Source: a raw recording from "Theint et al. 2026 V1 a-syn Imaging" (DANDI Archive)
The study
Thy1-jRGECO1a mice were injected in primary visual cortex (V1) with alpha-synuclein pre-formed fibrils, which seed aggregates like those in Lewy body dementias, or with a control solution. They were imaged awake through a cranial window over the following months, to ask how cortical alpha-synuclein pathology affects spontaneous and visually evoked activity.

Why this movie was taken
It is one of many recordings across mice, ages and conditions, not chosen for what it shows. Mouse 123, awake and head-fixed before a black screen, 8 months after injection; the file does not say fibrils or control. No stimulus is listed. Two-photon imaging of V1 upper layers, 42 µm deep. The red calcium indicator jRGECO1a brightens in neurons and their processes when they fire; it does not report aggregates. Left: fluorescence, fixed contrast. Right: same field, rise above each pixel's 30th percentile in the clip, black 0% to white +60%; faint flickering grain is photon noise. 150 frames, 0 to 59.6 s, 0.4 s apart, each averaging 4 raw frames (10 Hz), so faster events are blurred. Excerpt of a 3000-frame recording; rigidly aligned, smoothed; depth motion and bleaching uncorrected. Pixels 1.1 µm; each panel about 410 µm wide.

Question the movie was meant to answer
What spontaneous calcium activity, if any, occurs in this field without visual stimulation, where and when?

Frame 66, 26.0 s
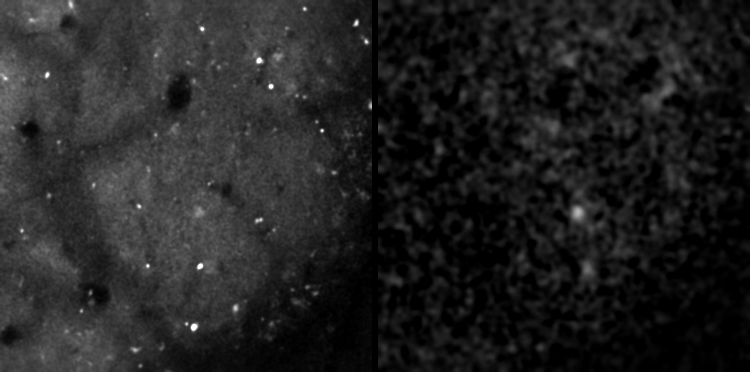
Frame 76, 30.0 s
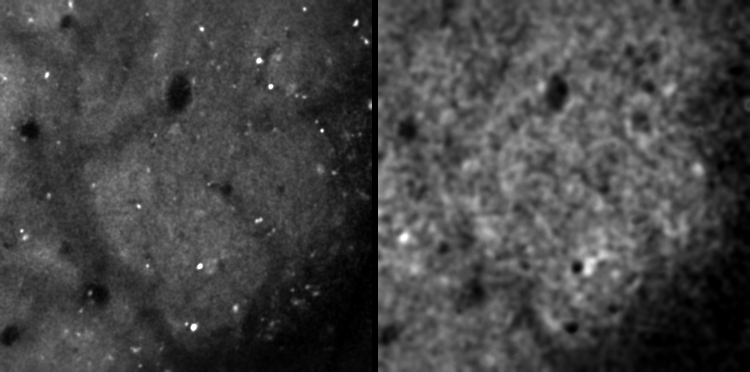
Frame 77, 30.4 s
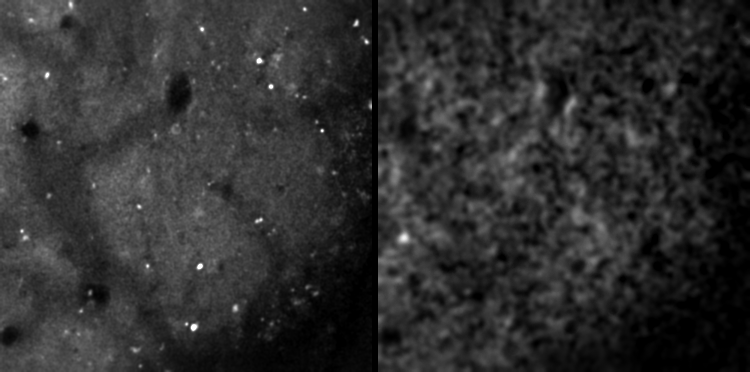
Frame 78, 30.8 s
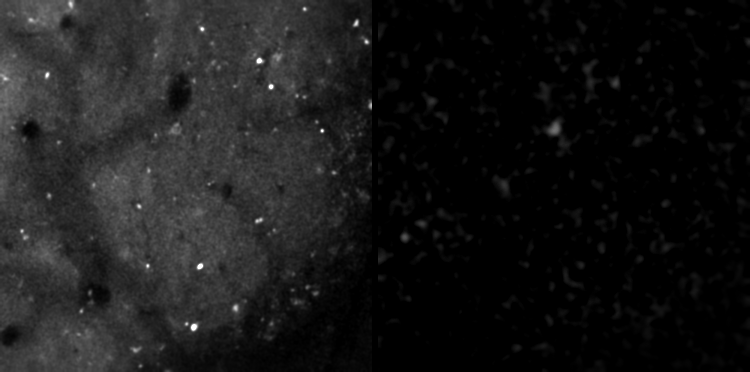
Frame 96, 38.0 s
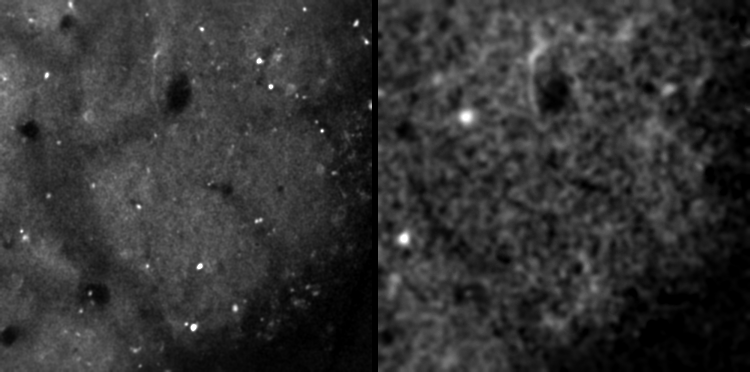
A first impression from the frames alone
A small cell-like source is most conspicuous in the lulls, when the surrounding neuropil is at its quietest. Seen: the source stands out at 22.0, 28.8, 30.8 and 40.8 s, and very faintly at 50.8 s, nearly always with neuropil at or below baseline. It is not conspicuous at the peaks of 38.0, 45.6 or 47.2 s. It fills a soft ring. At 22.0 s a faint streak runs from it up toward the vessel. Inference: one cell or thick dendrite may be driven out of phase with the tuft and axon population, or be suppressed during waves. Caution: a source is easier to see against a dark surround, so the anticorrelation may be partly a matter of visibility.

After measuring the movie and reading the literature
A shallow neuron that leans towards network lulls
One shallow nerve cell in an awake mouse's visual cortex peaked in below-average network activity in 5 of 9 events in this movie and 14 of 18 in a second recording of the same cell, a weak leaning towards lulls that looks far stronger by eye because the cell is easier to see against a dark background.

The tests that matter most could not be run: the full 3000 frames at 10 Hz, behaviour and cell type are not available. Those that could are mixed.

Upper V1 here shows field-wide rises in neuropil brightness separated by lulls. Below a large vessel gap sits a ring 11 µm wide with a darker centre, which looks like a small soma. Its strongest transient falls to a third within 0.4 s, as a neuron's might.

The reader's lull times are right. The claim of near-exclusive lull activity is not: 5 of 9 event peaks lie in the quieter half of frames, and one burst runs through the largest wave. Raw brightness rises with neuropil (r about 0.4), and a fitted subtraction leaves no correlation (-0.06). The impression owes much to contrast: similar rises stand fifteen times further above the surround at 40.0 s than at 30.0 s.

A weaker leaning remains. Event onsets fall in quiet frames (mean rank 0.28, p = 0.015), whereas active sources in the six movies average 0.59-0.65. A second recording, rec_16235765, contains the same cell (registration 0.945). There 14 of 18 peaks lie in the quieter half, with mean rank 0.38 (p = 0.037), but onsets are not significant (p = 0.11). Transients planted at random times are detected equally often at all neuropil levels, so the analysis does not create the leaning; against that null the peak results are borderline (p = 0.05-0.10). Some other sources lean the same way, and in the second recording some have deeper dips before their events.

Could processing produce it? Averaging four frames blurs fast order, so lead or lag cannot be read, and neuropil changes of under 0.4 s are lost. The 60 s excerpt gives few events, mostly in one spell. The right panel's floor at zero exaggerates lull events, but counts came from the left panel, linearised. Sharpness and nearby puncta do not explain the rises, though one event (4.4 s) coincides with slight movement. There is no projection; light from other depths enters the soma signal, and subtraction can only approximate it.

Best account: a weakly coupled neuron, perhaps leaning to troughs (55%). The cause is untested. Superficial V1 cells more active in quiet states are known (PMC9279161); what is left as new is one untyped cell leaning towards brief troughs in two recordings. The source paper could not be opened, the record does not mention this, and nothing here bears on alpha-synuclein.

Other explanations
1. Visibility (certain contributor to the impression; about 15% as the whole story). For: about fifteen-fold contrast-to-noise difference for similar rises. Against: detection in raw traces is equal across neuropil levels.

2. Chance or selection (about 30%). For: the clip was chosen for this look; 9 events, with 8 of 9 in one 20-52 s spell; peak tests of p = 0.05-0.10; onset test not significant in the second recording. The cell is also not unique. Here a source at y=26, x=30 has onset rank 0.15 from 3 events; in the second recording other sources have onset ranks of 0.28 and 0.37, one has a top-seven peak rank of 0.33 against its 0.32, and others have deeper dips (down to -2.7%) and larger rebounds (up to 4.1) than its -1.1% and 2.1. Against: same direction in the independent recording, 14 of 18.

3. Neuropil over-subtraction. For: 1:1 subtraction alone gives r = -0.26, and 16% of random positions do as badly. The zero-subtraction check is thin: it leaves 6 events here and 1 in the second recording (combined p = 0.034). Against: factors 0.3-1.0 give combined p 0.002-0.014, though the second recording alone gives p = 0.04-0.13, with 4-5 events at factors 0.3-0.5.

4. Depth motion or vessel change (about 5%). Against: template correlation 0.917-0.929 at six of seven events (quiet frames 0.925 ± 0.003), local puncta 97.1 against 95.3 ± 4.5. In favour: one event, 4.4 s, has 0.911 and a 0.58 px shift, and 24.4 s a 0.41 px shift; 22.0 s, the strongest, shifts only 0.10 px. Vessel area could not be measured free of neuropil.

5. Astrocyte or pericyte (about 5%). Against: fall to a third in 0.4 s, neuronal promoter.

6. Alpha-synuclein effect: untestable, group not given.

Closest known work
Nearest opened: PMC9279161 (Bugeon 2022; passages read). In V1 layers 1-3 some excitatory cells fire during inactive periods, and layer 1 Vip-Reln and Lamp5-Lsp1 cells are more active in quiet, synchronised states. Same: superficial V1 cells that oppose the active state. Differs: whole behavioural states, typed cells, many mice. Left as new: only that one untyped cell leans towards brief neuropil troughs in two recordings.

PMC7224697 (passages read): broad population coupling and 'soloists', citing Okun 2015; no trough firing in the passages read.
PMC5519560 (passages read): coherent neuropil must be separated from soma signal.
PMC6181368 (passages read): Thy1-jRGECO1a labels mostly projection neurons, GABAergic cells generally not accessible.
PMC5955878 (passages read): a minority of V1 cells stay active while neuropil is suppressed, in absence seizures.
PMC6226614 (abstract only): layer 1 NDNF interneurons inhibit distal dendrites.

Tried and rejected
Pixelwise anticorrelation: appears only under 1:1 subtraction here; with fitted subtraction it is -0.06 here and -0.20 in the second recording. 'Most lull-preferring source of 8 and of 25': withdrawn as a headline, because it depends on requiring five or more events and on the top-seven statistic, and is nearly tied in the second recording. Strongest-event results (above 5 SD, ranks 0.20 and 0.27): threshold chosen afterwards, not relied on. Upward streak as a dendrite: not above noise. Later rise of neuropil: not significant (combined p = 0.17). Lagged correlation of about -0.3 at one lag: not tested. Match to the 4-month movie: none (NCC 0.43). The last literature search, on down-state firing, was refused. Cannot be run here: full 3000 frames at 10 Hz, running, pupil, cell type.

